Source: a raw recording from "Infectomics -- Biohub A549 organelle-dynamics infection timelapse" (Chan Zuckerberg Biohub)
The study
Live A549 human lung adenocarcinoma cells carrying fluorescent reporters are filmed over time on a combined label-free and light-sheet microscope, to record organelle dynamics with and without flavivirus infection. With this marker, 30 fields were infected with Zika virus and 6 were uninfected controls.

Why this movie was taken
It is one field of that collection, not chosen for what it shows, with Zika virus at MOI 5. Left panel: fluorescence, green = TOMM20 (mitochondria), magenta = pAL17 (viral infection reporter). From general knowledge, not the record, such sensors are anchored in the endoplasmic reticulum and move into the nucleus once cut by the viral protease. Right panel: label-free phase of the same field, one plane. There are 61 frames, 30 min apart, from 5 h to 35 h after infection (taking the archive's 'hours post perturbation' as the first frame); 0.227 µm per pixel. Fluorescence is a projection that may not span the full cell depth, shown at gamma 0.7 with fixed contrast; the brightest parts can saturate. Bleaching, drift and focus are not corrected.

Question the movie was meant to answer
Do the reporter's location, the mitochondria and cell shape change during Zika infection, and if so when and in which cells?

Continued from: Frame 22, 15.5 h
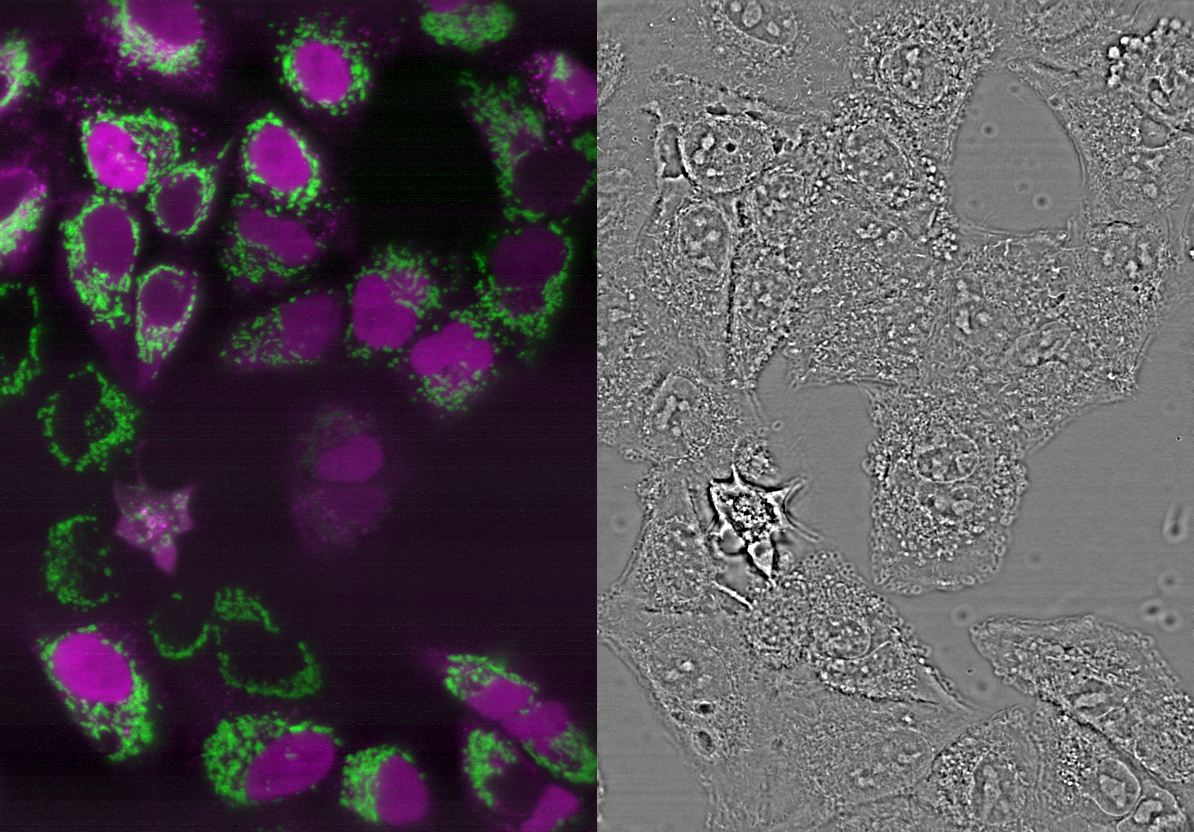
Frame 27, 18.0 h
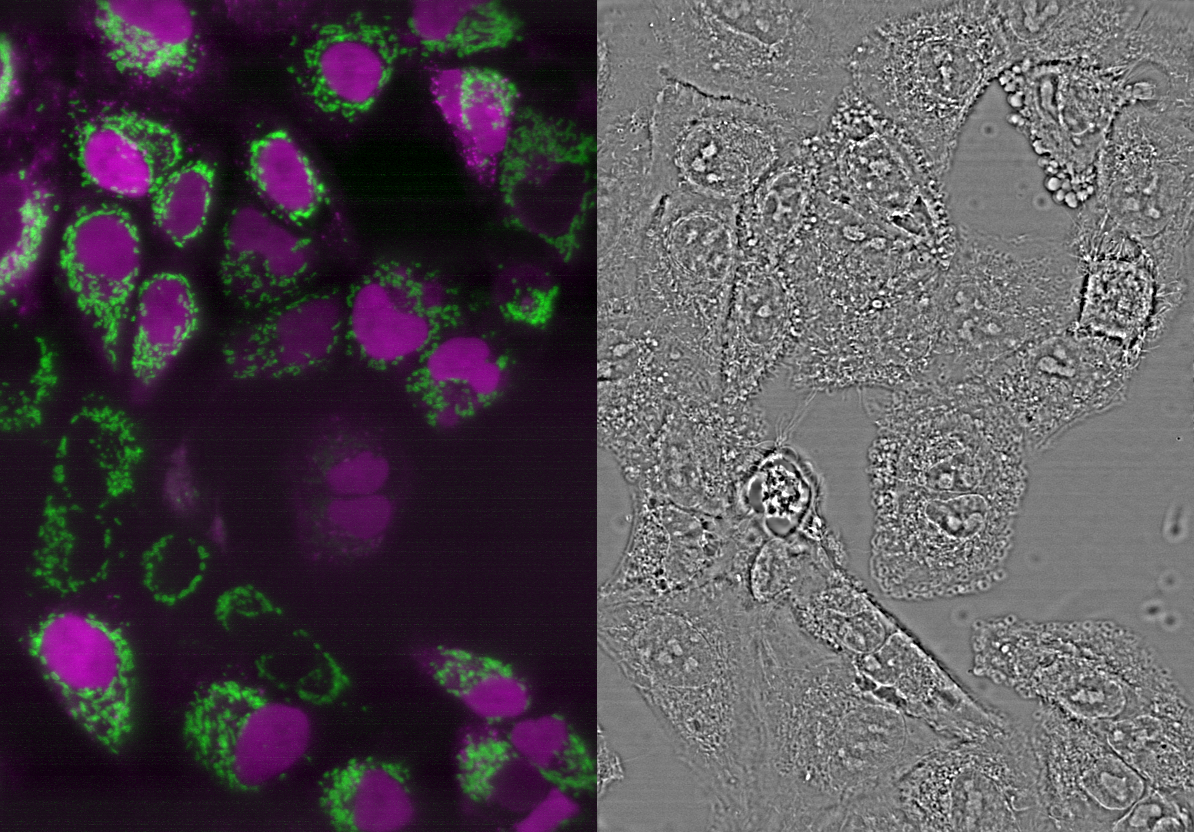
The reporter shift spreads to more cells, while death overtakes a cell that barely showed it. Both daughters of the upper-left pair gain nuclear pAL17, filling interiors that were dimmer than their rims. Their undivided partner roughly doubles its nuclear signal from 14.5 to 18 h without dividing, so protease cleavage is more likely there than post-mitotic refilling. In the binucleate-looking body the lower nucleus fills by about 17–18 h, matching the upper some 6–7 h after that one began. Both daughters of the cell that rounded at 5.5 h are now bright, with nuclei bending around a mitochondria-rich zone. The two daughters of the other early division instead fade, so response appears to follow lineage here.

A cell near the right edge, with only dim nuclear pAL17, stays flat through 17.0 h, is a blebbing ball by 17.5 h and an angular mass with clumped mitochondria by 18.0 h. Death is more likely than mitosis, so a strong nuclear signal does not precede every collapse. The upper-right blebbing cell still extends into the gap.

The earlier dying cell loses nearly all TOMM20 and most pAL17 by 17 h, probably through membrane rupture or degradation. Beside it, TOMM20-only cells open dark spaces along their margins from about 17 h. The bright-nucleus cell above the pair closes its marginal gaps and keeps its threads, so its retraction was reversible, not a commitment to death.

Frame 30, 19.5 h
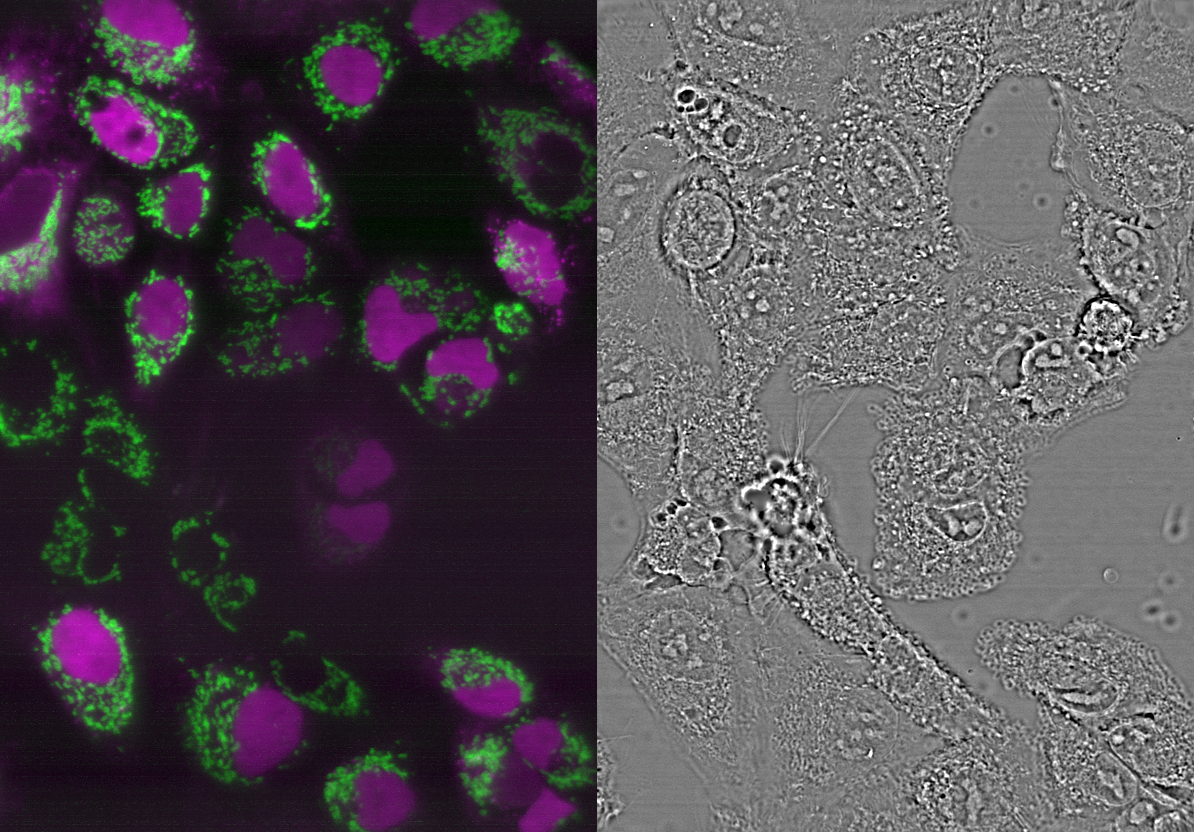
Reporter-bright cells survive and move, and the undivided partner of the upper-left pair enters mitosis. It rounds by 18.5 h on retraction fibres as its nuclear pAL17 pool disperses, which is complete by 19.0 h. Its TOMM20-labelled mitochondria break into short pieces, and it is still rounded at 19.5 h. Mitosis alone need not explain its earlier brightening: that began about 3 h before rounding, and its right-hand neighbour entered mitosis at 14 h without any such rise. Reporter release therefore does not block mitotic entry.

The blebbing upper-right cell elongates along the gap, then settles beside the dying cell with intact nucleoli; its blebs did not mean imminent death.

In the bright-nucleus cell above the pair, round bodies swell from 18.5 h and one leaves a pAL17-free hole over or in the nucleus, probably vacuolation. Of the two reporter-bright sisters beside the corpse, the lower opens dark spaces around its nucleus by 19.0–19.5 h. Their nuclei, and both in the binucleate-looking body, are notched. In Vero cells, Zika factories of distended ER lie along the nuclear edge with mitochondria gathered close (PMC5915449), but nothing here labels them.

A TOMM20-only cell beside the old corpse, roughened by dark marginal spaces, retracts further from 18.5 h, possibly early injury; without reporter, its infection status is unknown.

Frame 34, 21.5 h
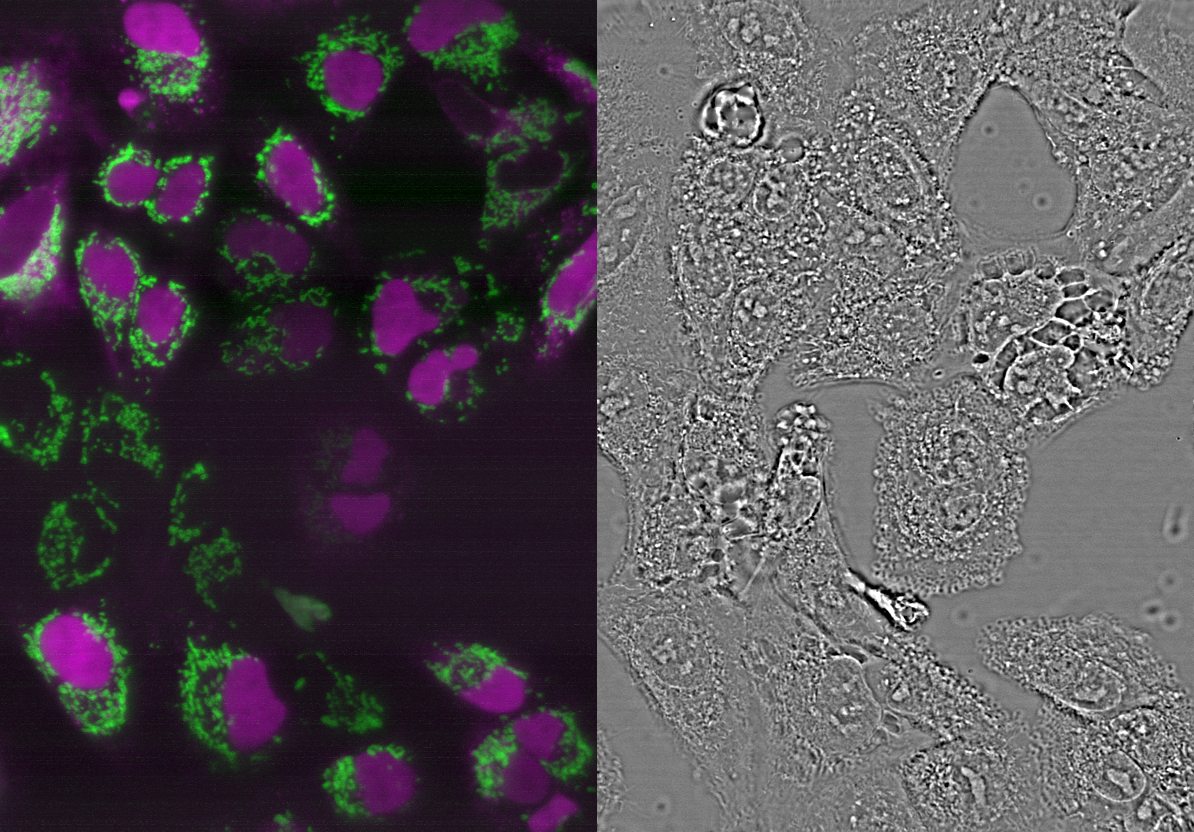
Vacuolation and death now strike reporter-bright cells, while neighbours still divide. The bright-nucleus cell above the former pair blebs by 20.0 h, as its pAL17 breaks into round bodies and its TOMM20 fades. By 21.5 h a refractile ball remains, with a small, intense pAL17 fragment nearby, so vacuolation preceded apoptosis-like death. Its earlier recovery of margins was only temporary.

The two reporter-bright cells flanking the corpse near the right edge are the sisters born from the cell that rounded at 5.5 h. The spaces around the lower one's nucleus spread, and by 21.0 h both are swollen with large, closely packed vacuoles. Their mitochondria thin out around these spaces, and one nucleus is pinched into two unequal lobes, probably by pressure. Zika causes ER-derived vacuolation and paraptosis-like death in other cells (PMC6971992), but swelling after corpse uptake is also possible, since the corpse's TOMM20 clump fades nearby. The two daughters of the other early division, just to their left, have lost most nuclear pAL17 and stay flat, so relatives share a response.

The rounded partner divides by 20.0 h. Its daughters refill with pAL17 to near their cousins' level by 21.5 h, consistent with re-import of the pool their mother already had. A cell with little pAL17 beside the upper-right gap also divides by 20.5 h and then flattens.

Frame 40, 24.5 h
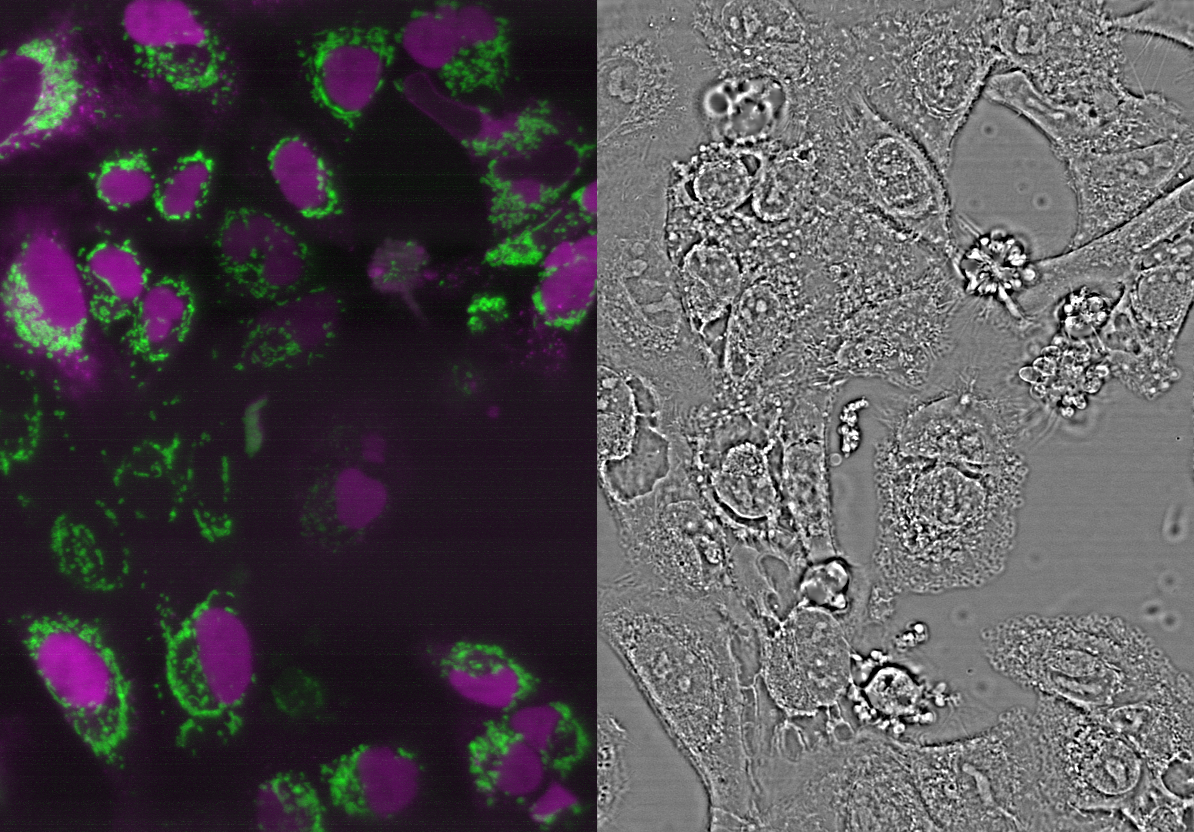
Death now becomes widespread, and it takes cells with and without visible reporter. The vacuolated sisters near the right edge contract: the upper loses most of its large spaces by 22.0–22.5 h, while the lower is still ringed by them at 23.0 h. The upper keeps a strong nuclear pAL17 pool until 23.0 h, then is a blebbing ball with dispersed reporter by 23.5 h. The lower follows by 24.5 h, having lost nearly all pAL17, probably through membrane rupture. Vacuolation therefore precedes an abrupt, apoptosis-like collapse, and the sisters die within about an hour of each other.

Two TOMM20-only cells also die, one blebbing by 22.5 h and the other by 24.0 h. Their mitochondrial label compacts or turns diffuse, with no sign of division. Perinuclear vacuoles also enlarge in surviving TOMM20-only cells. They are probably infected but unreported, though bystander injury is possible.

The four upper-left daughters keep nuclear pAL17 and fragmented-to-short mitochondria, but become sharply outlined around their nuclei, perhaps early vacuolation; one nucleus notches by 24.0 h. In the binucleate-looking body, a cleft opens between the halves at 24.5 h and only the upper nuclear pAL17 pool shrinks. This strengthens the reading of two apposed cells, the upper one now failing.

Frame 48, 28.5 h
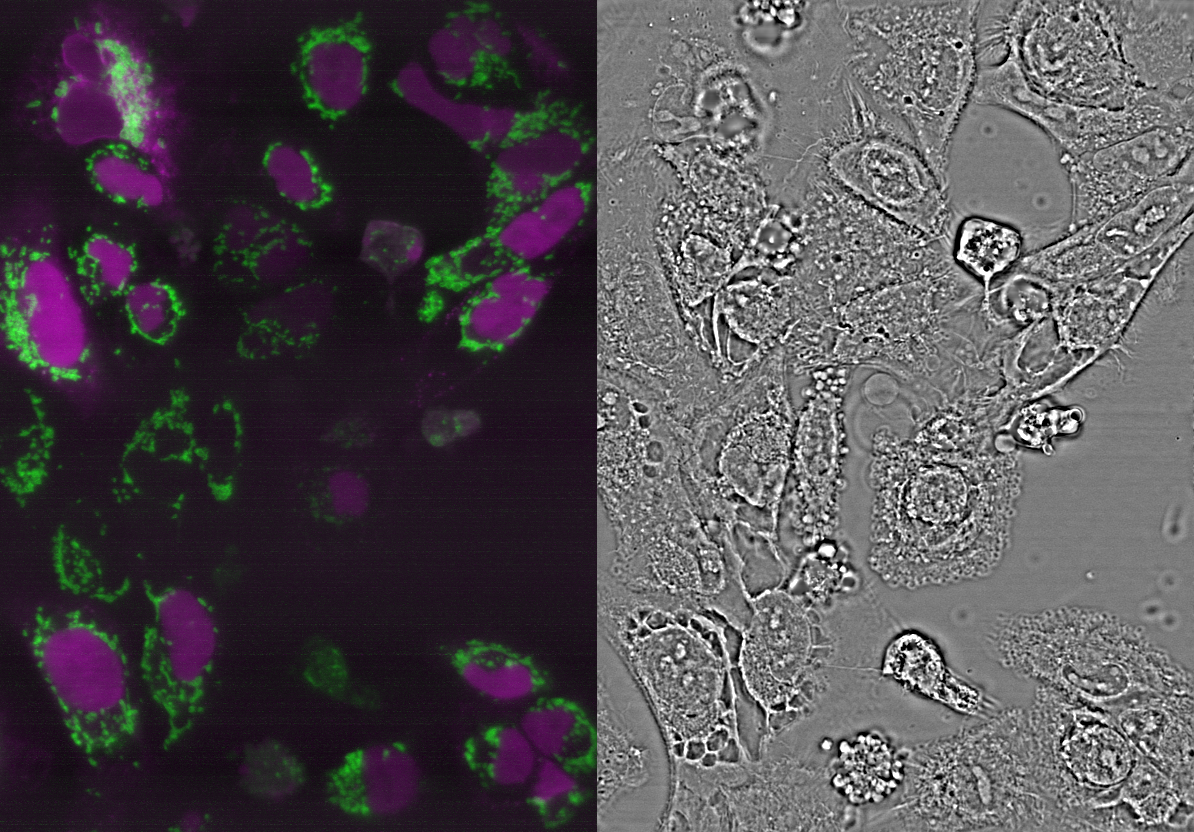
Death continues cell by cell, and pAL17 loss marks collapse in reporter-bright cells. One of the four upper-left daughters loses its nuclear pool and mitochondrial rim between 25.0 and 26.0 h, leaving a granular corpse; its three relatives keep nuclear pAL17 and short mitochondria. A reporter-bright cell at the upper-left margin is reduced to a refractile mass by 28.0 h. A TOMM20-only cell near the bottom blebs by 27.0 h, then shrinks to a granular ball with diffuse label, as in earlier deaths.

The lower-left cell responds differently. Vacuoles appear at its margin from 25.0–25.5 h, and by 26.0 h its nuclear pAL17 has fallen by about two-thirds within half an hour while reporter fills its tail. By 28.5 h the pool has regained about half its former level, without division, and mitochondria stay distinct. Transient nuclear-envelope rupture followed by repair and re-import is probable. Leaky nuclear pores are an alternative, since the flavivirus protease is implicated in cutting nucleoporins (PMC7354628). Nuclear signal can thus fall without death.

The binucleate-looking body separates: by 25.0 h its upper half has lost its nuclear pool and pulls back on radiating fibres, becoming a small granular body with its own mitochondria. The lower half stays attached with one filled, slowly fading nucleus, so these were almost certainly two cells.

Other reporter-bright cells, including those elongating along the right-hand gap, remain intact, so time from reporter shift to death varies widely.

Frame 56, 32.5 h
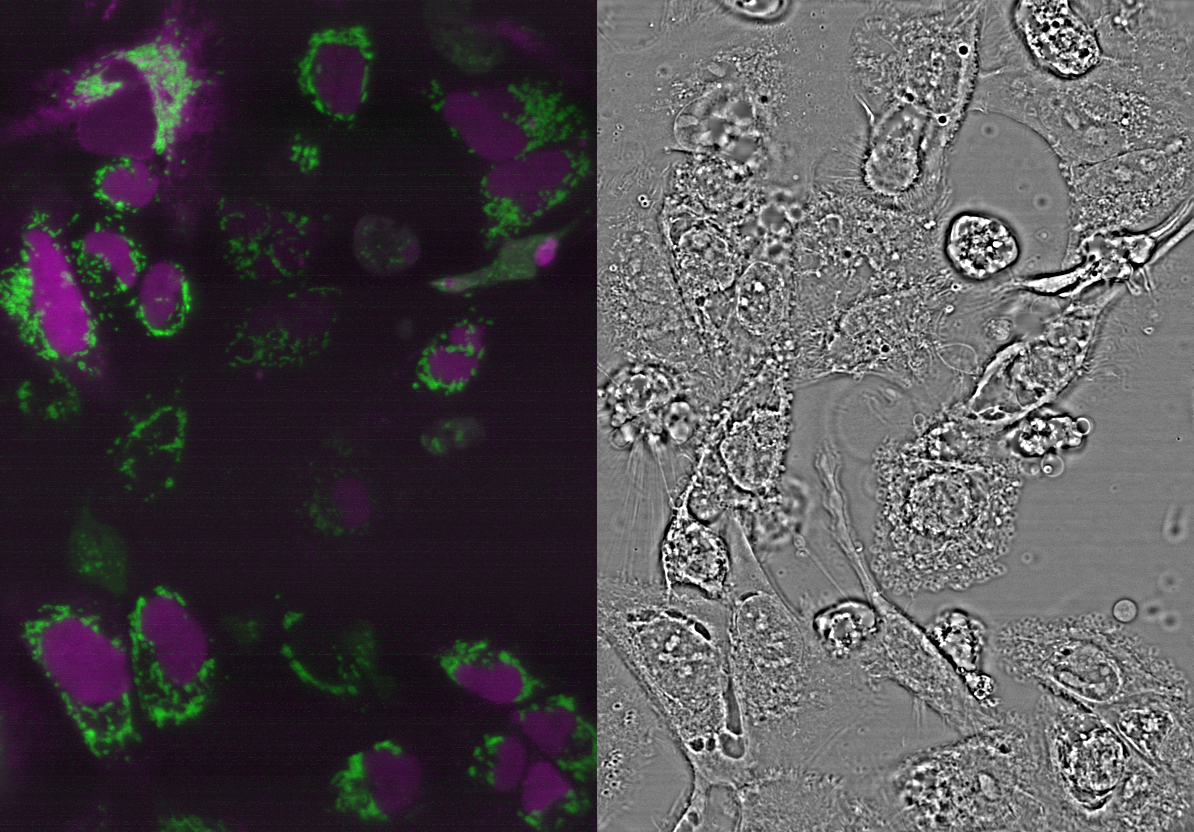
Death keeps reaching single cells abruptly. The upper reporter-bright cell on the right-hand gap keeps nuclear pAL17 until 30.0 h, then blebs and loses it by 30.5 h as TOMM20 turns diffuse. By 32.0 h it is a shrivelled remnant with a compact pAL17 fragment, perhaps condensed nuclear material. Its lower neighbour survives with a more deeply lobed nucleus. A top-right cell and a lower-left TOMM20-only cell follow the same blebbing sequence, and the vacuolated TOMM20-only cell at the left edge collapses onto retraction fibres by 32.5 h.

Other injured cells recover or persist. A TOMM20-only cell edged with granules smooths out, then elongates and migrates downward with distinct mitochondria. The lower-left cell leaks a second time: its nuclear pAL17 falls by nearly half at 30.0–31.0 h, with reporter back in the tail, and is restored by 32.5 h as many marginal vacuoles disappear. Repeated loss and recovery supports envelope rupture with repair. The lower mononucleate survivor of the two apposed cells stays spread. A reporter-positive cell at the bottom looks vacuolated only because the bottom corpse has come to lie over it.

The upper-centre bright cell gradually loses nuclear pAL17 and then rounds up and pulls away from its neighbours by 32.0–32.5 h, leaving a compact TOMM20 clump. It is probably detaching and leaving the imaged depth, so leakage cannot be inferred.

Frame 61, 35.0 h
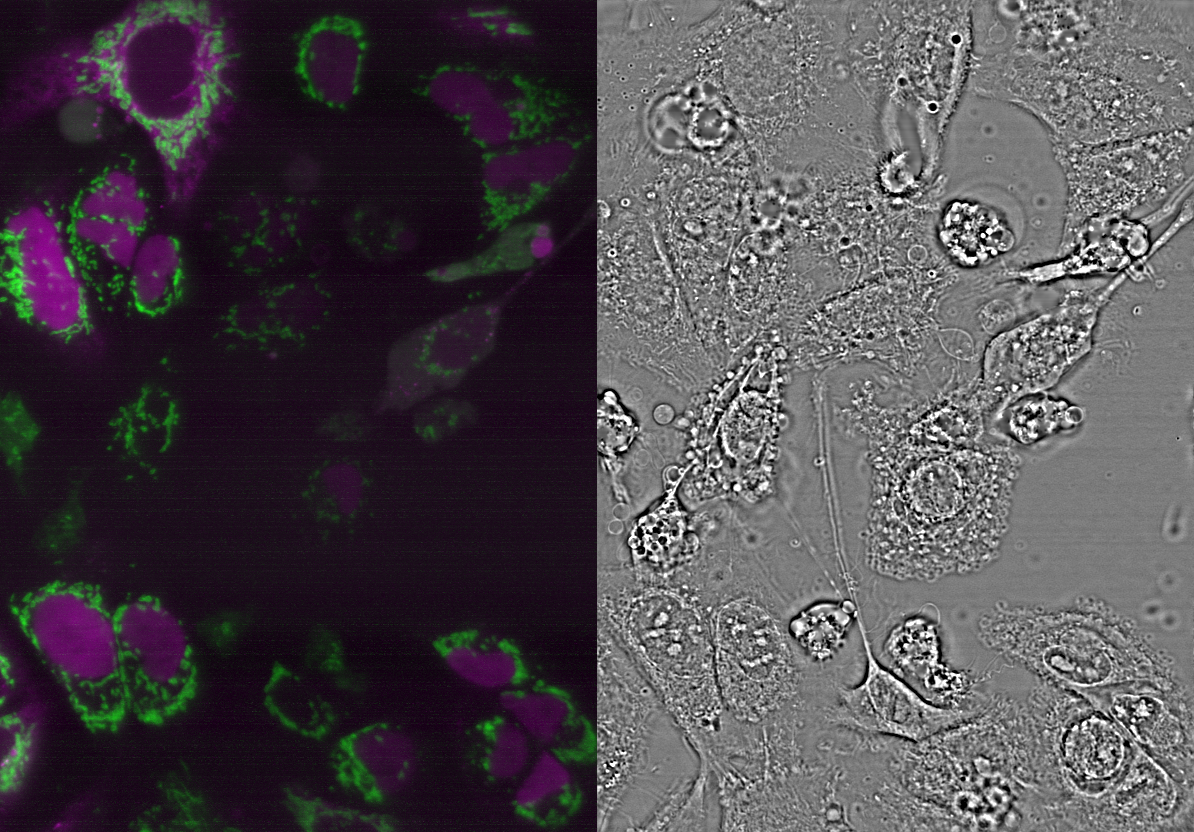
The lower cell on the right-hand gap now loses its nuclear pAL17 without blebbing. At 33.5 h reporter appears in its cytoplasm, at 34.0 h the nuclear level has halved and by 35.0 h the pool is nearly gone. Its total reporter signal also falls by about half and TOMM20 dims abruptly, leaving small pieces in a granular, still attached cell. Leakage from the nucleus comes first; failure of the plasma membrane probably follows, so this looks like death without blebbing rather than a repaired rupture.

The large upper-left cell spreads its mitochondrial threads around a nucleus that ends at about one-third of the surrounding pAL17. Its reporter therefore looks mostly uncut at 35 h, although its infection status is unknown. Two reporter-bright nuclei below it come together by 33.5 h with mitochondria between them; contact or fusion is possible. The lower-left cell and its neighbour close their gaps and keep nuclear pAL17. The TOMM20-only cell above them remains a granular ball and the collapsed left-edge cell breaks into refractile pieces, while the migrating one shortens its body, leaving a long tail. The detaching upper-centre cell ends as a small knob on an out-of-focus strand, with no signal left.

Overall, responses remain asynchronous: reporter shifts precede some deaths, but mitochondria often stay distinct until collapse. The two flat sisters that never kept a nuclear rise are still attached at 35 h. Without a direct viral label, infection remains an inference.

